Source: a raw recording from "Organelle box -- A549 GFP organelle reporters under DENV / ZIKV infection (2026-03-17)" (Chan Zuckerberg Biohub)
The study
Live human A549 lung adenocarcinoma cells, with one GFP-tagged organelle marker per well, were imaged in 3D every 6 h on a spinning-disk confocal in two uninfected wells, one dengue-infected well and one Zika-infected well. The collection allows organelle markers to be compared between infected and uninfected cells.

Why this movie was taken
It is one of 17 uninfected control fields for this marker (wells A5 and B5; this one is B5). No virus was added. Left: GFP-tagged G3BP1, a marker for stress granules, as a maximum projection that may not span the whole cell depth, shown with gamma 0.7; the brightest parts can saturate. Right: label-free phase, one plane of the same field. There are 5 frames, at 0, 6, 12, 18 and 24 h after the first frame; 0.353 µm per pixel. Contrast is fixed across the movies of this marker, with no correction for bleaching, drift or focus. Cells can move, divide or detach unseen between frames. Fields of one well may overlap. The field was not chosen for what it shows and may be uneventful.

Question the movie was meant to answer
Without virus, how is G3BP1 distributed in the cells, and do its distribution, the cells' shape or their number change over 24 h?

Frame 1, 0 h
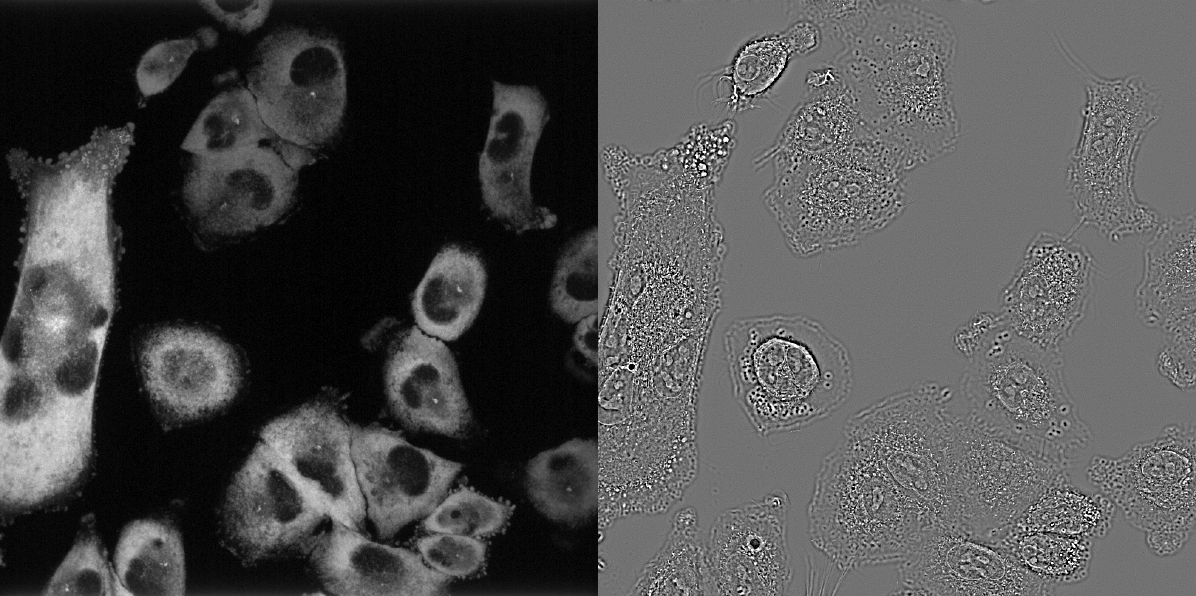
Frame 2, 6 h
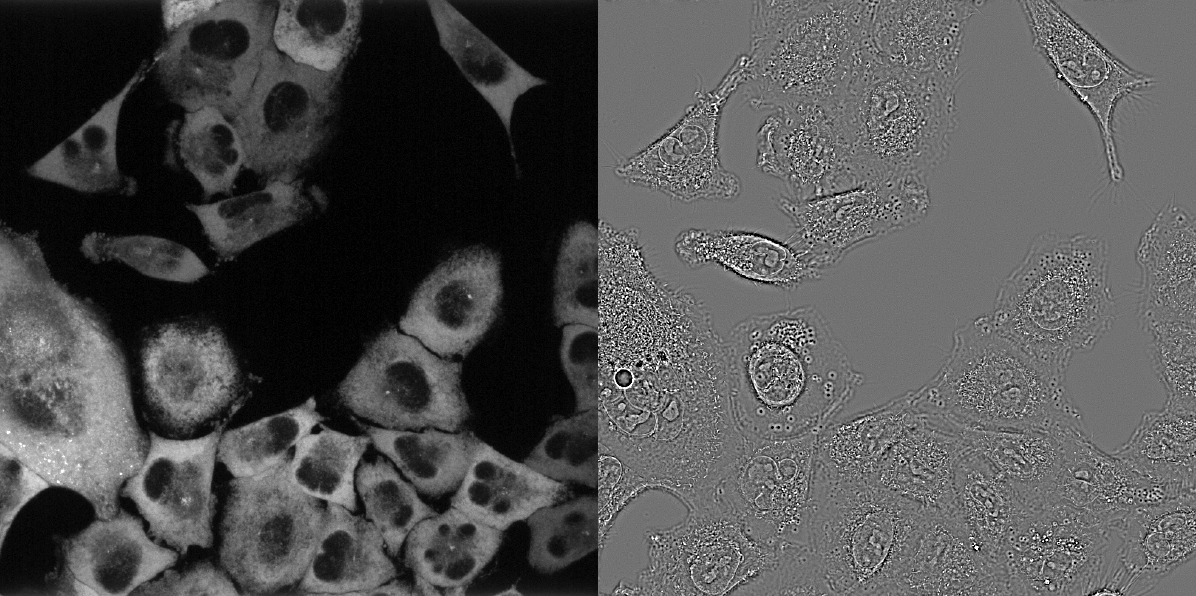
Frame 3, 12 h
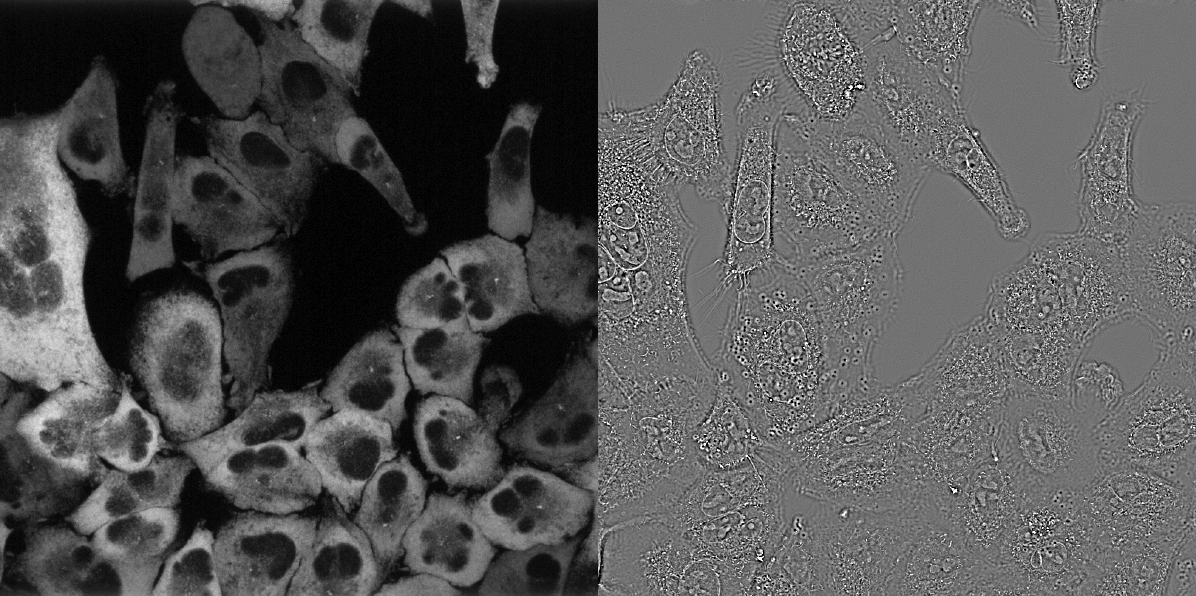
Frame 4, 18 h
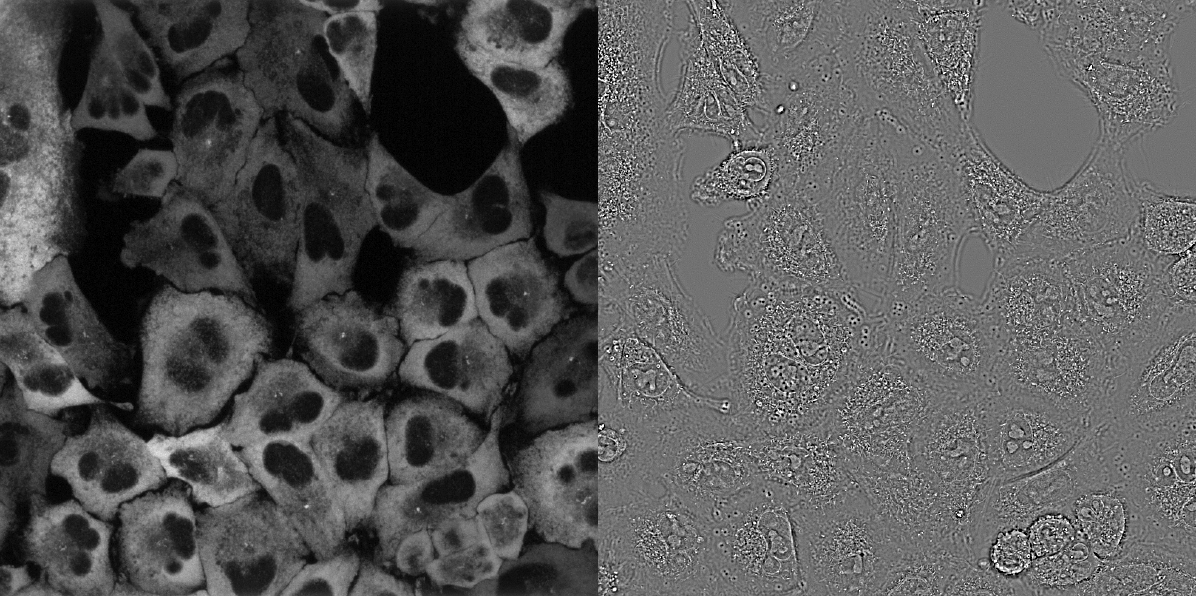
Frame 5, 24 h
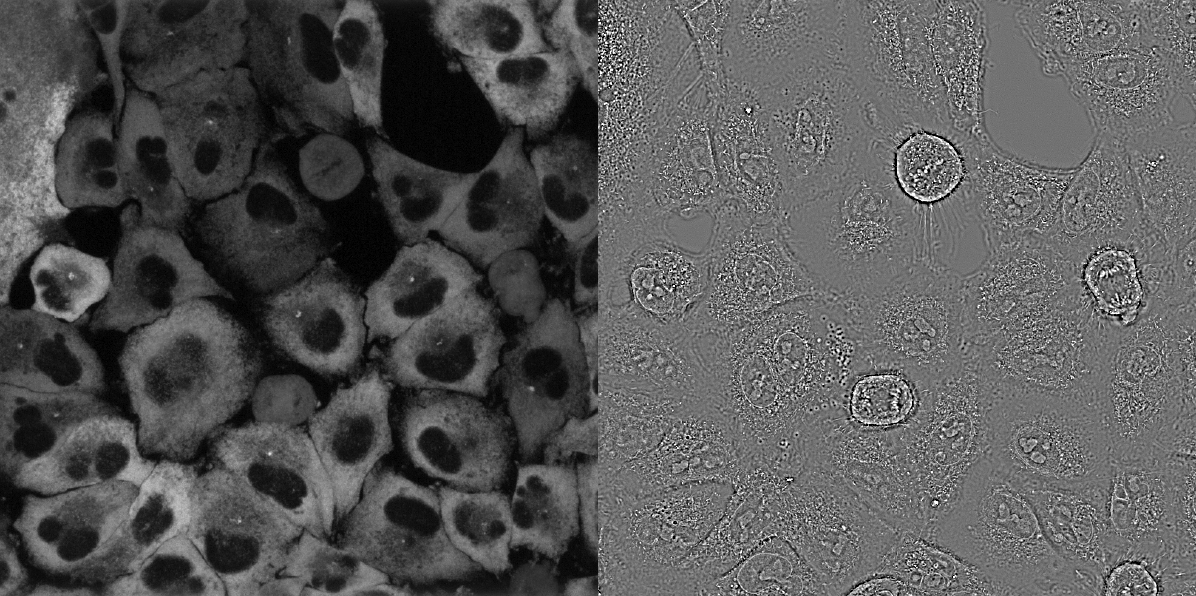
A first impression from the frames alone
One giant cell forms and loses dozens of G3BP1 foci without virus. Seen: the cytoplasm is smooth at 0 h, holds about three dozen bright puncta at 6 h and is nearly smooth at 12 h in the visible part. Neighbours keep diffuse G3BP1, and the cell's dispersed signal does not rise first. Known: stress granules form and dissolve within hours. Inference: this is a cell-autonomous, reversible condensation, so something inside this cell triggered it rather than the medium. The foci sit on one side, not around the nuclei, which suggests a local trigger or vesicle-associated structures.

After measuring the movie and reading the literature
Brief protein specks in uninfected lung cancer cells
In cultures without virus, one giant multinucleated cell showed a patch of about 17 to 30 small, faint specks of the stress-granule protein G3BP1 in one of five images taken six hours apart, and one ordinary-sized cell in another uninfected well showed a much stronger episode, so nothing here ties the specks to giant cells.

G3BP1 is normally spread through the cytoplasm and gathers into stress granules when translation stalls (established knowledge). The tests that would identify these specks as stress granules (a second marker, RNA, depth, cycloheximide, imaging every few minutes) cannot be run here. A blind search of cytoplasm windows also came out against the giant cell: its 6 h patch is not an outlier in relative contrast, while the same search picks out the infected fields and one other control cell.

Within the giant cell itself the change is visible and measurable. Peaks above 50% local contrast number 1, 13 and 0 at 0, 6 and 12 h, and the distribution is strongly skewed only at 6 h. The specks are near point-like, lie in one patch below the nuclei and hold about 0.5% of the signal. The regions were drawn after the specks were seen, and the mottled cell at 18 and 24 h again gives peaks, with dips beside them. In absolute brightness the cluster of 17 strong peaks tops 20 control field-times (next 13), but not at a looser threshold, and that test favours bright cells. Dispersed signal dipped 14% and did not rise first.

Another control movie matters more. In uninfected1_8 at 18 h one ordinary-sized cell is filled with bright specks and scores 26.7 in the blind search, above every other field-time, control or infected. At 12 and 24 h cells at that place are diffuse, and phase shows a living cell there at 24 h, although its identity is inferred. So 2 cells in 4 control movies had specks, one giant and weak, one ordinary and strong. Uninfected1_2 and uninfected2_5 show none beyond the usual juxtanuclear spots, and their large cells look smooth. Nothing ties the specks to giant cells.

A projection that misses part of a tall cell, or a cell moving past the field edge, could produce both appearance and loss; field-wide focus is steady but does not exclude this. Debris or endosomal material is also possible. Vesicle association has no support: rings are at chance and phase shows no vesicles. A trigger inside the cell is a fair guess, since neighbours in the same medium stay diffuse, but is untested.

The nearest paper opened, PMC6399301, already reports small spontaneous stress granules; PMC12978184 shows A549 G3BP1-GFP granules mostly clear within 4 h. What is left is that single untreated A549 cells were caught with specks. The practical point, resting mainly on one cell, is that a speck-positive cell in this dataset is not by itself proof of infection.

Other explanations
(a) Projection or depth effect: granules or a brighter layer always present and only captured at 6 h, or moved outside the field or projection (about 15%). For: dispersed signal also dipped 14%; the archive's projection may miss part of the cell, which is also cut by the field edge. Against: field-wide sharpness is steady (phase high-frequency 14.9, 15.0, 15.9; GFP edge 0.093, 0.092, 0.096 at 0, 6, 12 h), but that does not test depth within this tall cell. (b) Debris, autofluorescence or endosomal material on or in the cell (about 15%). For: point-like, faint, one frame, no second channel. Against: confined within the cell outline; no matching phase objects by eye, though phase is one plane. (c) G3BP1 at damaged endolysosomes (about 10%): for, one-sided patch and precedent PMC10686833; against, apparent rings are at chance (6 points, null mean 6.25, p=0.87), no matching vesicles, no membrane marker. (d) Noise or texture (about 5%): for, blind test not significant; against, 13 peaks above 0.5 against 1 and 0 in the same cell, with two dips.

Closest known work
Nearest: PMC6399301 (opened, passages): spontaneous stress granules without added stress in mouse liver, much smaller than arsenite ones, and a slight rise in basal granules in cells after Bmal1 silencing; same: small granules without added stress; differs: tissue and population level, no single-cell time course. PMC12978184 (opened, passages): A549 G3BP1-GFP knock-in cells, granules within minutes, 74% positive falling to 10.3% at 4 h after washout; same cell type and marker, and shows that an episode fits in a 6 h gap; differs: chemical trigger. PMC8976915 (opened, passages): a small fraction of uninfected bystander cells form G3BP1 foci by a paracrine signal; differs: infected cells share that culture. PMC10686833 (opened, passages): granules next to damaged endolysosomes; differs: induced damage. PMC4237350 (opened, passages): small granules after UVC in part of the population, G3BP1 even in controls, which speaks against common basal granules. PMC6199859 (abstract only): A549 giant cells after staurosporine; abstract mentions no granules. Left as new: only that 2 single untreated A549 cells were caught with foci in a time course.

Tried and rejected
Whole-field relative peak counts: no rise at 6 h, dominated by edges, nuclei and texture. Strong-peak clustering: patch highest only at the strict threshold and blind to the strongest control cell, so not used as proof of uniqueness. Blind window test: flags uninfected1_8 at 18 h and the infected fields, not the giant cell; the 14.4 in main 0 h lies at the giant cell's blebbed upper corner. Ring test: at chance. Phase match: none by eye. Giant-cell specificity: not supported. Literature on polyploid, multinucleated or senescent cells and basal granules: no direct match.

